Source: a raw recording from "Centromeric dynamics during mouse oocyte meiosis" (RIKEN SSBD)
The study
The collection holds confocal time-lapses of mouse oocytes on SUMO, PIAS ligases, Sgo2 and PP2A at centromeres, and on centromeric cohesion. This is one recording of several with Rec8-fragment reporters, and was not chosen for what it shows.

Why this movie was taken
The oocyte expresses mEGFP-Rec8f(nc)-mCherry-CENP-C, two tags at kinetochores joined by what is, by its name, a non-cleavable Rec8 fragment ("mut" in the file name); sister movies use the cleavable form. By this design, cutting the linker would free mEGFP from mCherry-CENP-C. Left: fluorescence, green mEGFP and magenta mCherry (assignment probable; the archive's colour key seems copied from another set), maximum projection of 5 planes 3.9 µm apart. Right: transmitted light, middle plane. 193 frames, about 2 min apart, 0 to 383.2 min; field 35 µm, 0.138 µm per pixel. The starting stage and any treatment times are not recorded. Whole-field jumps are probably re-centring. Images are smoothed, gamma 0.8, with fixed contrast per channel for this movie; bleaching is uncorrected. The widely spaced planes may miss spots, and projection hides depth.

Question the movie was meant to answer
Probably, how do the two tag signals at kinetochores compare over time when the Rec8 linker is non-cleavable?

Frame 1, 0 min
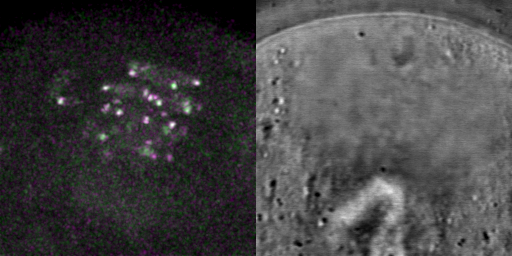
This is a mouse oocyte in meiosis, the division in which cohesin containing Rec8 holds 20 bivalents together. In other work, APC/C activity at anaphase I destroys securin and cyclin B, freeing separase to cut Rec8 along the chromosome arms. Sgo2 recruits PP2A to centromeres, keeping Rec8 there dephosphorylated and resistant to separase, so sisters stay paired until meiosis II. The reporter anchors mCherry at kinetochores through CENP-C and joins mEGFP to it by a Rec8 fragment. Cleavage should let mEGFP diffuse away while mCherry stays. Here the fragment is non-cleavable, so this is the control: any mEGFP loss would have to come from bleaching, turnover or something other than separase.

At present the linker looks largely intact, because most kinetochore foci carry both tags. A few favour one tag, perhaps through noise or movement between exposures. The kinetochores are spread through roughly 19 by 13 µm of cytoplasm beneath the cortex, with one well apart from the rest, and no narrow plate or two separated sets is evident. Faint reporter haze trails from several foci as streaks lying along one axis, as if the chromosomes were stretched in a bipolar spindle. Transmitted light shows a smooth, granule-poor zone there, consistent with a spindle excluding organelles. This probably represents late metaphase I or the very start of anaphase, seen partly in projection, although prometaphase cannot be excluded from one frame.

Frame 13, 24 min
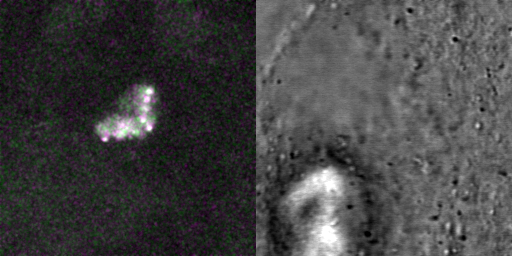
The oocyte goes through anaphase I. Its kinetochores form two sets about 15 µm apart by 4 min, 21 µm by 6 min and 25 µm by 8 min, as homologues are drawn to opposite poles. The sets part roughly parallel to the nearest cortex, and by 8 min the cell surface over the gap between them has folded, probably as a furrow begins. This segregation implies that separase has cut endogenous arm Rec8, yet foci in both sets keep mEGFP with mCherry-CENP-C, and the tag ratio stays within about 10% of its starting value. In two sister recordings with the cleavable linker, mEGFP falls by half or more relative to mCherry within about 6 min of separation. The linker here therefore appears to withstand the enzyme while it is active.

From 12 min only one set is followed, after the field is re-centred. Between then and 24 min its chromosomes gather from about 13 to 11 µm into a bent mass, probably as they cluster at the pole in telophase. The set's total signal in both tags rises by about half between 6 and 24 min, more than crowding alone should give, so new reporter may be loading or more kinetochores may lie within the imaged planes. A faint beaded line crossing the granule-poor spindle region, about 17 µm from the set, is probably the forming division plane, but polar body extrusion is not clearly shown.

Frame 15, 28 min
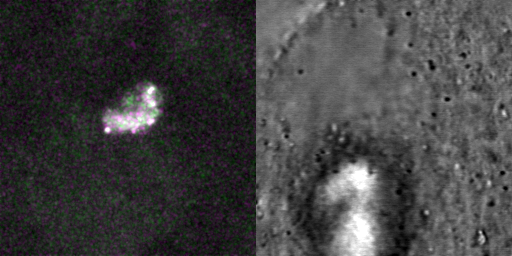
The followed chromosome set changes little and stays clustered at its pole, consistent with late telophase I. Its kinetochores keep the same bent arrangement, about 8 µm across. Its two arms draw slightly closer, but this is barely beyond the variation between frames and may partly reflect rotation in depth. The chromosomes show no sign of dispersing. In other work, mouse oocytes go from meiosis I to II without an interphase, so a compact set is expected until a new spindle forms.

The kinetochores still carry both tags more than 20 min after segregation began, with no clear mEGFP loss beyond flicker between foci. This again fits an uncut linker. Separase is probably being inhibited again as securin and cyclin B recover, so later retention would be a weaker test of resistance to cleavage.

The granule-poor zone persists between the chromosomes and the membrane line, perhaps as remaining spindle microtubules. Completion of cytokinesis is still not visible.

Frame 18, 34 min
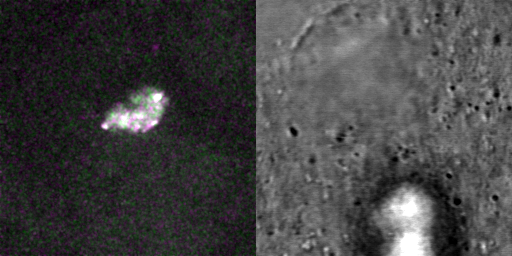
The chromosomes stay clustered and condensed, now a little more tightly packed. At 28 min the kinetochores outlined a clear bend; by 34 min its hollow has mostly filled, leaving a wedge about 9 µm long. The notch was still visible at 32 min, so this could be continued pole clustering or the set turning in depth. Granules and a large refractile body deeper in the oocyte shift relative to the chromosomes, so the cytoplasm is moving around a set that holds together. The granule-poor zone persists toward the membrane line, consistent with a remaining spindle, but no furrow closure is seen.

Both tags remain on most kinetochores, with no progressive mEGFP loss. Some foci along one edge favour mCherry, but this varies between frames and could be channel offset. A faint mCherry-only spot about 9 µm from the set recurs and moves separately; it is more likely an aggregate or autofluorescent granule than a kinetochore that lost mEGFP.

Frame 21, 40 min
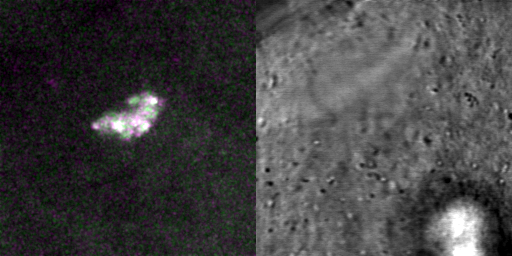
The chromosomes remain a single condensed set at their pole, without spreading or a new plate, consistent with late telophase I or the brief interval before the meiosis II spindle forms. The kinetochores turn and flex together: they are a rounded cluster at 36 min, a pointed wedge at 38 min and notched again by 40 min. The hollow's return suggests that the filling I reported at 34 min was mostly rotation in depth, not lasting compaction.

A faint band within the granule-poor zone runs parallel to the set and lies closer by 40 min (about 6 µm, from roughly 10). This could be shortening midzone microtubules, but a focus change is as likely because the beaded membrane line also disappears. The refractile body, possibly injection oil, slides about 7 µm past nearly stationary chromosomes.

Most kinetochores still carry mEGFP with mCherry, again fitting an intact linker. Several faint mCherry-only spots now appear at scattered positions, supporting granules or noise over detached kinetochores.

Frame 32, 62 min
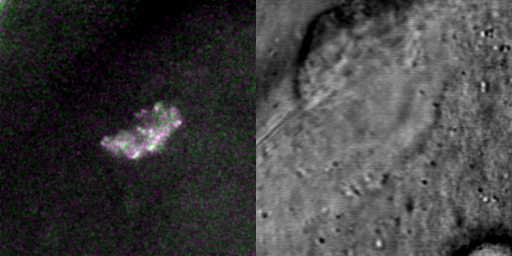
The oocyte has probably extruded, or nearly extruded, its first polar body. A rounded, dark-edged profile becomes visible beside the granule-poor zone from 48 min, and by 62 min it sits against a sharp surface line. Drift or a focus change may have revealed it rather than formed it then, and with no second kinetochore set clearly seen inside it, its identity and full abscission remain unproven.

The retained chromosomes stay condensed, about 10 µm from that surface, but loosen slightly: the kinetochores span roughly 12 µm by 62 min, up from 10, mostly at the end. The smooth zone now overlaps part of the set and has a curved inner border, perhaps from microtubules reorganising into the meiosis II spindle, though no bipolar array or plate is evident.

Both tags dim by 62 min, so spreading, depth or bleaching explains this better than cleavage. The foci lean slightly toward mCherry, but one frame is not a trend, and mEGFP clearly remains.

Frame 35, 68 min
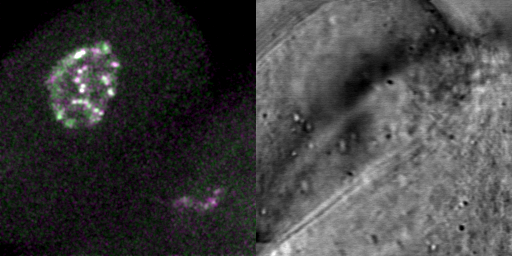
The oocyte has separated its homologues into two compartments, and the second set now comes into view in what is very probably the first polar body. That set lies inside a domed profile, beyond a paired membrane-like line and about 22 µm from the retained chromosomes. This supports the polar body I left unproven at 62 min, though full abscission is still unresolved. A glow at the field edge at 62 min suggests that rolling or refocusing revealed this set, rather than formed it.

Its kinetochores are discrete and spread over an oval of about 10 by 12 µm, with haze between them and along the rim that leans toward mEGFP, most clearly at 64 min. The chromosomes may be loosening, or the reporter may be on chromatin or inside a re-forming nucleus; an end-on view is also possible.

Most polar body foci carry both tags, as an intact linker predicts. The test is weaker now, however, because in sister recordings with the cleavable linker kinetochores regain most of their mEGFP over roughly the hour after anaphase, probably by loading new reporter. The retained set dims abruptly in both tags from 66 min without a lasting shift in their balance, probably because it lies deeper or out of plane.

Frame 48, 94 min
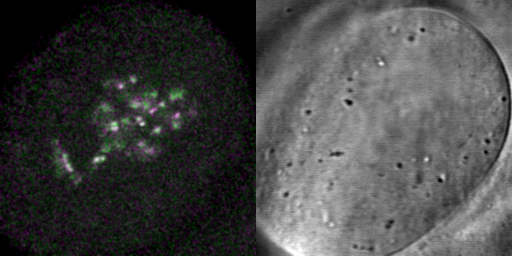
The chromosomes in the probable first polar body lose their compact oval arrangement and disperse, while the oocyte's own set is out of view by 72 min. Their kinetochores hold a ringed oval until about 76 min, then its rim breaks up from 80 min and the group spreads to roughly 20 µm by 94 min, including a streak that separates at one end. The oval also turns, but rotation alone would not easily explain the wider spread and gap. Loss of the spindle's constraint and cytoplasmic movement are probable causes. This weakens my suggestion of a re-forming nucleus. The streak could be stretched chromatin or aligned kinetochores.

The compartment's smooth, rounded edge supports separation from the oocyte, though its base leaves the field and abscission is unproven. At about 25 µm by at least 35 µm, it is large for a mouse polar body.

Many foci retain both tags despite dimming and shifting tag balance, so uncut linker still fits; depth, bleaching or degeneration could explain the dimming.

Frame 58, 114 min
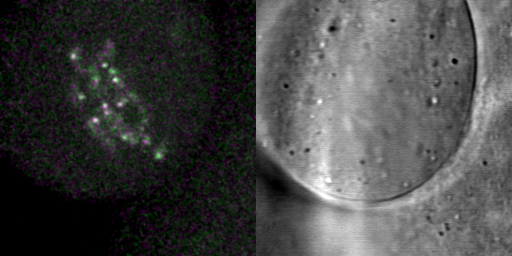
The chromosomes in the probable first polar body are rearranging as a loosely connected, mobile group, not scattering further. The outlying kinetochore streak breaks into fainter foci by 100 to 104 min, and by 108 min most foci lie within about 15 µm. They then turn and draw out into an oblique array roughly 20 by 8 µm by 114 min. The progressive dispersal I inferred at 94 min was therefore overstated. Remaining or reassembling microtubules could hold them together, but cytoplasmic flow, evident from shifting granules, and rotation in depth could also reshape the group. No plate or anaphase separation is visible.

The compartment now shows a continuous curved boundary against adjacent granular cytoplasm, probably the oocyte's. This strengthens the case for separation, although part of the margin remains outside the field.

Discrete kinetochores still carry both tags and, if anything, favour mEGFP by 114 min, the opposite of linker cleavage. Some dimming probably reflects depth or bleaching, and mCherry may be bleaching faster.

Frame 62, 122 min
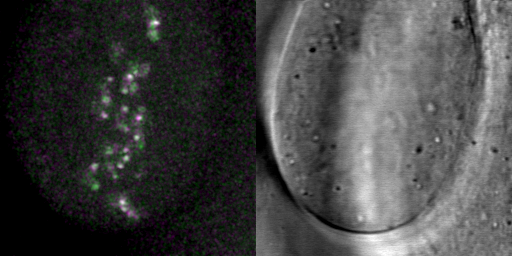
The chromosomes become strung out along the compartment's long axis, as a scattered array without a plate. From 114 to 122 min the oblique kinetochore array turns and lengthens, from about 24 µm at 116 min, including a far cluster newly brought into view, to 28 µm. Microtubules could be drawing it out, but untilting and cytoplasmic flow would serve as well. The smooth lane beside the array is poor evidence for a spindle, because its bright band continues beyond the cell margin and is probably optical shading. A gap opens before the cluster at the other end, near the rounded margin, by 122 min. Because many foci remain between the ends, this does not look like anaphase. The far cluster was probably outside the field at 114 min, so the group was then less compact than I reported.

At about 29 µm wide, the compartment may be an unusually large polar body or one product of a near-symmetric division.

Most foci still carry both tags. The lean toward mEGFP at 114 min was partly flicker, but since the start of the recording mEGFP has gained about 15% on mCherry, across a change of chromosome set. Faster mCherry fading or new reporter could explain that; linker cleavage would do the opposite.

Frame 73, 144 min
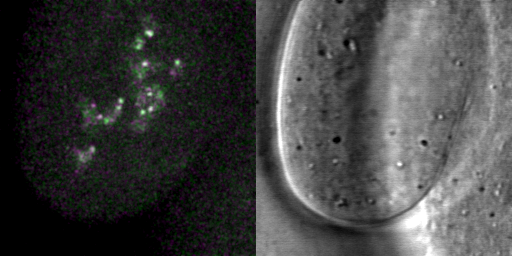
The chromosomes fold and draw inward as a flexible, loosely linked group, and none of this looks like anaphase. From 126 to 132 min their kinetochores still form a long array of about 29 µm, partly split into two parallel strands. By 136 min it has shortened to about 22 µm, and by 140 min to about 19 µm, as the far end curls into a hook. At 144 min that hook has opened into smaller clumps, and the end nearest the rounded margin lies deeper in the cytoplasm. A rigid spindle would not easily bend this way. The smooth lane also stays aligned with the cell while the array turns oblique to it, as expected of optical shading and not of a spindle. Cytoplasmic flow, suggested by rearranging granules, probably reshapes the group, with residual microtubules or chromatin links holding neighbours together. Tilting could exaggerate the shortening.

Fewer foci are distinct, perhaps through overlap or missed planes, but most still carry both tags. This gives no sign of linker cleavage, though separase activity here is unknown.

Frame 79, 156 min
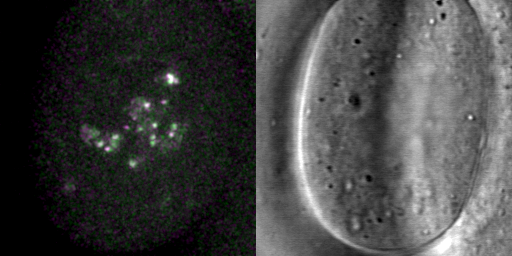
The chromosomes in the probable polar body keep their loose, multi-clump arrangement, with no plate and no separation into two sets. Their kinetochores still span about 20 to 22 µm if the faint outlying clump is included, so the inward drawing reported at 144 min does not clearly continue. That clump fades abruptly between 150 and 152 min, while the cluster at the opposite end brightens and granules come into or leave focus. A change in focus or depth is therefore likelier than chromosome loss. Several kinetochores sit in close pairs about 1 µm apart beside hazy patches that may be chromatin; these could be sisters still joined, but identity is not proven. The smooth lane remains fixed along the cell while chromosomes cross it, further favouring optical shading over a spindle.

The compartment's margins now also curve inward toward its far end, strengthening the case for a separate, oversized cell.

Most in-focus kinetochores retain both tags, again consistent with an intact linker, though separase activity here remains unknown.

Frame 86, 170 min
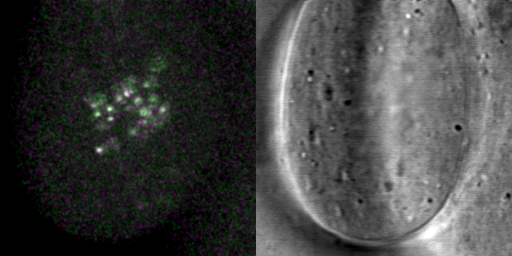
The chromosomes in the probable polar body remain a loose, flexible group and draw together modestly, with no plate and no anaphase. The arm nearest the outer membrane folds toward the central foci, so the main kinetochore cluster narrows from about 14 to 11 µm across by 170 min, most clearly after 166 min. Residual microtubules or chromatin links, stirred by cytoplasmic flow, could do this, but turning in depth could too.

The group as a whole need not be more compact, because the outlying clump still exists. It reappears at 164 min as several discrete kinetochores, just when the compartment's margin changes focus and the clump at the opposite end vanishes, then the pattern reverses. This supports my earlier depth explanation and argues against chromosome loss.

Close kinetochore pairs persist, compatible with sisters still held together. Most foci keep both tags; by 170 min some favour mEGFP, opposite to what cleavage would produce. This fits an intact linker, although separase activity here remains unknown.

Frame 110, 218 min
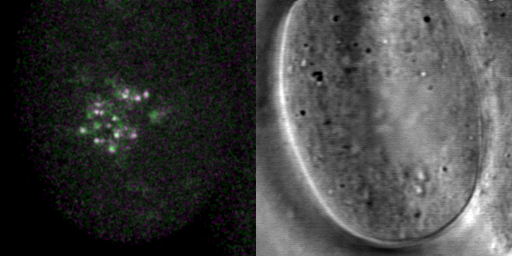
The chromosomes in the probable polar body settle into one rounded group, with a small outlying clump that keeps its distance and then passes out of view. The main kinetochore cluster stays about 10 to 11 µm across until roughly 210 min, changing from an open ring at 178 min to an evenly spaced oval at 194 min, and is slightly smaller, about 9 µm, at 218 min. Residual microtubules or chromatin links probably hold it together. An end-on view of a crude spindle is also possible, but no plate or anaphase is seen.

The outlying clump swings around the cluster at about 8 to 11 µm from its centre and resolves into at least two kinetochore foci at 210 min. It dims at 212 min and cannot be identified with confidence after that. The faint focus about 6 µm from the centre at 218 min is probably not the clump drawn inward, because a short arm of the main group already reached about that far at 210 to 212 min, when both were visible together. The clump has more likely left the imaged planes. Because it moves independently, a tight tether is unlikely; flow or a weak attachment may carry it.

Most foci keep both tags, and the clump often favours mEGFP, again opposite to cleavage.

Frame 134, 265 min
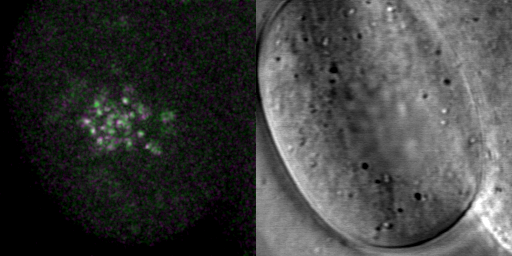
The chromosomes in the probable polar body keep one rounded main group, about 9 to 10 µm across, while the outlying clump remains flexibly associated without being absorbed. The clump is clear again by 224 min, about 8 µm from the group's centre with a smaller focus between them, and stays 8 to 9 µm out until about 238 min. It then appears nearer and fainter at 241 min. By 249 min a curved chain of kinetochores joins it to the main group, but gaps reopen by 257 min, and two small outliers are visible at 265 min. This favours a loose link through chromatin or residual microtubules over free drift, although overlap in depth could mimic the chain. Neither a plate nor anaphase appears.

Granules continue to rearrange around the group. The compartment's edge meets the neighbouring cell at a sharp cleft, further supporting separation, but its far end stays outside the field.

Most kinetochores still carry both tags. By 265 min they are dimmer and several lean toward mEGFP, again not the loss expected from linker cleavage; depth or bleaching is likelier.

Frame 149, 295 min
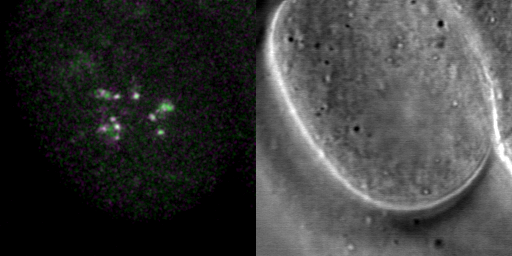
The chromosomes in the probable polar body remain one loose group through 291 min, with the outlying kinetochores joining its edge and partly separating again. The whole group stays roughly 12 to 13 µm across, and no plate or anaphase appears, so flexible links still explain it better than an organised spindle.

By 295 min only about a dozen foci remain visible, in three small groups. The compartment's lower edge also appears smaller in cross-section, and its rim turns from dark to bright, so a shift in depth has probably carried many kinetochores between or beyond the imaging planes. Disassembly within four minutes is unlikely. A diffuse, mEGFP-leaning patch that becomes clearer near the group from 285 min may be out-of-focus chromatin or reporter aggregate.

Both tags disappear together from the missing foci, whereas cleavage should spare mCherry. The remaining foci are bright in both, so depth explains much of the dimming I noted at 265 min better than bleaching. This still fits an intact linker.

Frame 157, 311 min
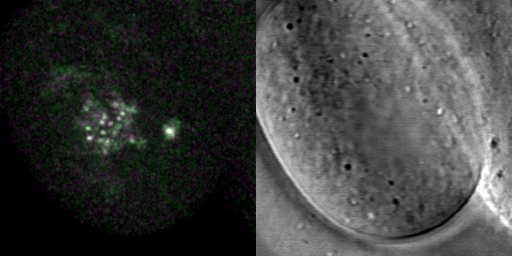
The chromosomes in the probable polar body draw into a more compact main group and leave the outlying clump behind. Many kinetochores are visible again by 297 min, confirming that the sparse set at 295 min came from a depth shift. At 297 min the clump sits on the group's edge; a gap opens by 301 min and is clear by 305 min. The clump barely moves, while the foci nearest it become fainter and the main group narrows from roughly 12 to 8 µm by 311 min. Links within the group therefore probably outlast those to the clump, though a faint trail of foci still reaches toward it and rotation in depth could contribute. One clump and one large group, without an earlier plate, do not suggest anaphase.

The clump becomes a compact spot with a halo, probably crowded kinetochores on chromatin; it dims at 309 min and recovers, so depth matters. Most foci keep both tags, again consistent with uncut linker. The diffuse mEGFP-leaning patch persists apart from the kinetochores, its nature unresolved.

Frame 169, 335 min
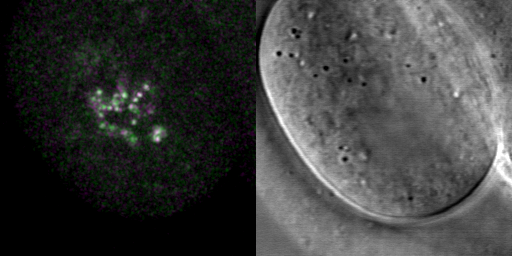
The chromosomes in the probable polar body loosen again and reach back toward the outlying clump, so the separation at 311 min was not lasting detachment. The kinetochore group stays compact at 315 min, then becomes clefted by 319 to 323 min. From 327 min the clump lies closer. By 331 to 335 min the group has opened into an upper band and a lower chain of foci around a hollow, the chain ending about 3 to 4 µm from the clump. The distance from the clump to the group's centre falls from roughly 8.5 to 6.5 µm. Flexible chromatin links or residual microtubules carried by flow fit this better than poleward movement, though rotation in depth could add to it. No plate or anaphase appears.

The clump resolves into two or three foci by 335 min, supporting crowded kinetochores. Its tag balance flips, favouring mEGFP at 315 min and mCherry at 323 min, while most kinetochores keep both, consistent with uncut linker. The diffuse patch becomes a faint arc and varies from frame to frame, but it is still there at 335 min, so it is a lasting structure whose visibility probably depends on depth. It could be chromatin or aggregated reporter.

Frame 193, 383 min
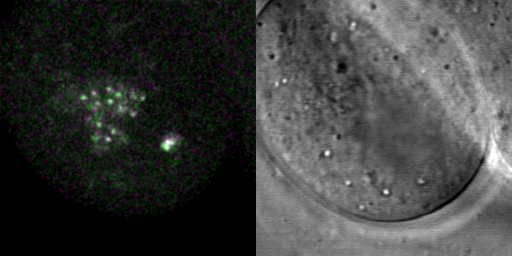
The chromosomes in the probable polar body first bridge to the outlying clump, then lose that visible bridge. At 343 min a lower chain of kinetochores runs nearly continuously to the clump; by 351 min it has broken into separate foci. Those nearest the main group gather into a small lower cluster by 367 min, joined to the upper band through a narrow neck at 383 min, while the clump lies about 9 µm from the group's centre, up from about 6. A flexible link that stretched and gave way would fit, but rotation in depth could mimic it. No plate or anaphase appears.

The clump fades at 359 and 375 min and returns each time, sometimes as an mEGFP-leaning haze, so depth governs its brightness and apparent tag balance.

Most kinetochores still carry mEGFP with mCherry at the end, more than six hours after segregation. This fits a non-cleavable linker, but the strongest test remains anaphase I; later separase activity is unknown.

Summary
In meiosis I, separase cuts Rec8 on chromosome arms so that homologues part, while in other work Sgo2-PP2A protects centromeric Rec8. CENP-C anchors this reporter at kinetochores, so cutting its linker should release mEGFP and leave mCherry. The oocyte was probably in late metaphase or at anaphase onset at 0 min. Its kinetochores formed two sets 15 µm apart by 4 min and 25 µm by 8 min, implying separase activity. One set then stayed clustered and condensed, probably in the oocyte, until about 62 min. From 64 to 68 min the other set came into view in a rounded compartment, very probably the first polar body, though abscission was never proven. Its chromosomes loosened, stretched to about 28 µm by 122 min, folded inward by 144 min, then formed a flexible main group with an outlying clump until 383 min. No plate or second anaphase was seen. Residual microtubules, chromatin links and cytoplasmic flow probably shaped the group; depth changes complicated many details.

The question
Answered fairly well for anaphase I. Both tags stay together at most kinetochores while the homologues separate, and the mEGFP to mCherry ratio stays within about 10% of its starting value through 24 min. In two sister recordings with the cleavable linker, the ratio falls by half or more within about 6 min of separation and stays low for roughly 20 to 30 min. A second oocyte with the non-cleavable linker shows no such fall. The difference fits a linker that separase does not cut, although contrast differs between movies, so only changes within each one can be compared.

Later frames test cleavage weakly. Separase is active only for a short window in meiosis I and is then inhibited again [PMC12436617], and even cleavable-linker kinetochores regain most of their mEGFP over about an hour, probably through new reporter. Here the ratio drifts slowly toward mEGFP, by about a quarter or more over the recording. Cleavable-linker movies also lean toward mEGFP late, so this may reflect faster mCherry fading or new reporter. The followed set also changes between 62 and 68 min, so the record is not one continuous intensity trace.

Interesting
1. The probable polar body is large, about 23 to 29 µm wide and at least 35 µm long. Its counterpart in a cleavable-linker recording is about as large, and one in another non-cleavable oocyte is about 23 by 31 µm, so the non-cleavable linker is unlikely to be the cause. The homologues parted roughly parallel to the nearest cortex. In other work most oocytes begin anaphase with the spindle perpendicular to the cortex, and polar bodies are larger when the spindle fails to migrate after anaphase onset [PMC6168559]. Poor spindle positioning is therefore plausible, with compression or injection as alternatives. Whole-cell imaging with tubulin and actin markers, comparing uninjected oocytes, would test this.

2. Its kinetochores stay discrete for five hours without a visible plate, and the outlying clump repeatedly approaches and separates. Flexible links through chromatin or microtubules are plausible, but rotation and loss from the imaged planes could mimic them; confidence is moderate to low. Finely spaced stacks with DNA and tubulin labels, plus nocodazole, would separate these explanations.

3. Close kinetochore pairs, about 1 µm apart, appear around 156 to 170 min. They could be sisters still joined by protected cohesin, perhaps showing that Sgo2-PP2A protection also works in the polar body. Confidence is low because pairs were not tracked. Chromosome spreads stained for Rec8, Sgo2 and centromeres would test it, as would acute Sgo2 or Rec8 removal.

